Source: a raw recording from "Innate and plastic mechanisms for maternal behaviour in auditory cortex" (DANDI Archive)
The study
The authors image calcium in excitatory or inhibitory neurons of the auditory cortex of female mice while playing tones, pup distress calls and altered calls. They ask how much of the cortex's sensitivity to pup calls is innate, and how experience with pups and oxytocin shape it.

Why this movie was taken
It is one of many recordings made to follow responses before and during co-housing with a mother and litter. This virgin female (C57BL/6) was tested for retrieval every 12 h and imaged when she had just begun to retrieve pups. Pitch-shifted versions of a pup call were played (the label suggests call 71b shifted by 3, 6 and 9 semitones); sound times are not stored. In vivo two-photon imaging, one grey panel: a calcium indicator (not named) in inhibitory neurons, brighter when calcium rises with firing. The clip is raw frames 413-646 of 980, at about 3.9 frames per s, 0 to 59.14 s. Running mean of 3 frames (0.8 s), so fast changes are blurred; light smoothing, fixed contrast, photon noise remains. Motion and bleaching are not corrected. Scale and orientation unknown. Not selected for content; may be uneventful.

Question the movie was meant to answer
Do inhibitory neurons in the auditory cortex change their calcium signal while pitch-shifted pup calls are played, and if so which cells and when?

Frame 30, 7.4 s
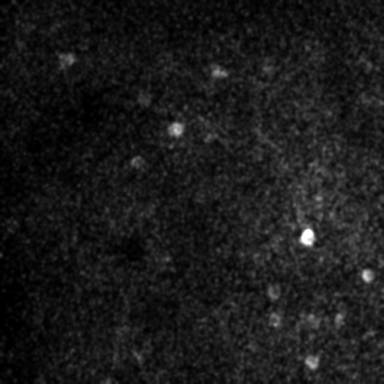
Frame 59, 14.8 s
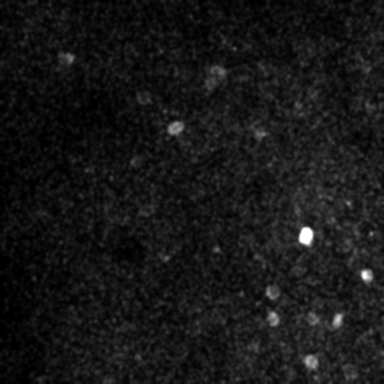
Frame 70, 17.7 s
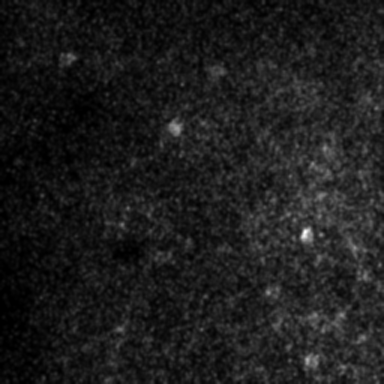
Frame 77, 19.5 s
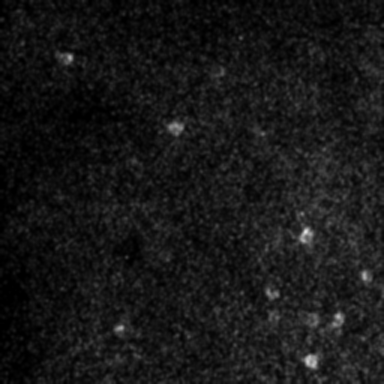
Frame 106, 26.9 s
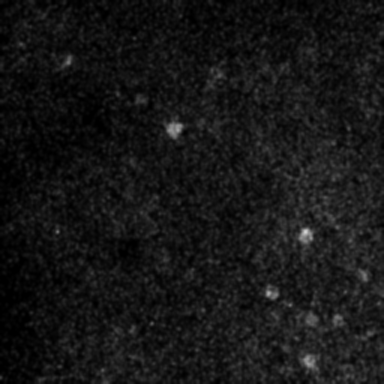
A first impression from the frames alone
Likely call-evoked neuropil waves look smaller when the bout-firing cells are already active. The two weakest waves (about 40% near 8 s, about two thirds near 49 s) arrive while the brightest neuron and field-edge cell are in a bright state. The strongest (about 100% or more near 18, 29 and 59 s) arrive when both are low. The 38 s wave is an intermediate case that starts from a low state, so the relation is imperfect with six waves. If real, the ongoing activity of one set of inhibitory neurons, or the brain state it reports, may set the gain of the response in other inhibitory processes. Interneurons that inhibit other interneurons, or arousal, could do this. Different pitches, chance, or a changed baseline could give the same pattern.

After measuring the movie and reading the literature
Waves smaller when certain cells are active: unproven
In six sound-locked brightenings of inhibitory processes in one mouse, responses tended to be smaller when two cells were already bright, but this does not show clearly in five trials from the same field a session earlier, and the unrecorded order of the sounds could explain it.

The decisive tests come first: none can be run. Which sound was played, and whether the mouse was aroused or moving, are not recorded, and only six of the recording's trials are in the clip. The one repeat possible in the same field, a session earlier with other calls, gave weak relations (rho -0.10 bright cell, -0.30 edge cell, 5 trials).

What is seen is orderly. Inhibitory processes across the field brighten every 40 frames, 6 of 6 times, at a trial phase shared with another recording of this mouse and with NV33 hearing pitch-shifted calls. That these waves are sound-evoked is a sound inference.

Their size varies about threefold. The smallest (8 s) arrives with both named cells bright, and the two largest (29, 59 s) with both dim. The rest depends on how size is measured. By peak, the 38 s and 49 s waves tie, the correlations are -0.71 and -0.77, and significance rests on the first wave. By mean over the wave, 49 s is second weakest as the reader said, and the correlations are -0.89 and -0.94, stable when any wave is omitted. Pooling both sessions, 11 trials, the edge cell gives one-sided p 0.023 to 0.045 and the bright cell 0.058 to 0.105, uncorrected. The 18 s wave contradicts the description: it was large though neither cell had yet fallen low.

Sound identity is a serious confound. Three shifts are named, and grouping trials in threes orders the peaks in this movie; the same group is weakest in NV33 (corrected p 0.047 for these two movies). Against it, the order is inferred after the fact, the grouping breaks with the mean measure, NV28 is near noise, a non-pitch movie shows the same weak group, and spatial maps did not favour the pairing.

Processing is unlikely to have made the pattern, but limits it. The 3-frame mean lowers peaks, contrast clipping compresses the bright cell's high values before the first two waves, the excerpt cuts the last wave, and high activity is concentrated early in the clip, so time and state are partly inseparable.

Raised ongoing activity accompanying smaller sound responses is published for excitatory auditory neurons during locomotion. At most, this is a hint of the same relation in inhibitory processes in one mouse. Nothing here shows that the named cells cause it: at 13.6 s neuropil and the edge cell rise together. The source paper could not be opened.

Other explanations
1. Arousal or movement state raises some cells and lowers evoked responses, about 30%. FOR: wave-mean correlations -0.89 and -0.94 stable to leave-one-out, pooled edge p 0.023-0.045; within presumed sound class the peak-edge relation stays negative (r -0.90, 3 df; 2 of 3 pairs agree; bright cell r -0.66, 1 of 3 pairs); published precedent. AGAINST: weak in the earlier session; image motion unrelated (rho 0.08 and 0.01), though that is a poor proxy; no behaviour recorded.
2. Chance with six events and selected cells, about 22%. Of the extra cells tested, (338,318) agrees with the edge cell (rho -0.77) while (136,161) gives -0.03.
3. Direct inhibition by these interneurons, about 6%; no causal test. FOR: the missing wave in the earlier session (frame 80) followed the bright cell's highest state (2025). AGAINST: there the largest wave (0.87) followed a level of 1521 and a wave of 0.15 followed the lowest, 1238; at 13.6 s neuropil, edge cell and (338,318) rise together.
4. Processing, about 2%: see observation and full report.

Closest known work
Nearest: PMC10499203 (opened, passages). Same: two-photon imaging of mouse auditory cortex in which raised pre-stimulus ongoing activity goes with smaller baseline-subtracted sound responses. Differs: excitatory neurons, locomotion measured, 985 neurons from 7 mice. Left as new: the same relation in inhibitory processes for pup calls in a newly retrieving virgin, shown here only as a six-event hint. PMC6751373 (opened, passages): movement lowers evoked spiking in auditory cortex; VIP activation tends to raise it, opposite to a simple suppressive role. PMC8387235 (opened, passages): pup-call responses in co-housed virgins by single units and photometry; no trial-by-trial state analysis in the passages seen. PMC6510533 (not opened, abstract): ongoing fluctuations explain evoked variability in mouse cortex. PMC8058405 (not opened, abstract): VIP network does not mediate locomotion effects in auditory cortex.

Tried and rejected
Changed neuropil baseline: under 7% variation, rejected as the sole cause. Image motion: no relation, weak proxy. Sound cycles of 2, 4 and 5 trials: no shared phase. Spatial fingerprint of each sound: inconclusive. General population state across movies: no consistent sign. My first-draft verdict of 'not real' was withdrawn because the wave-mean measure strengthened the reader's relation.

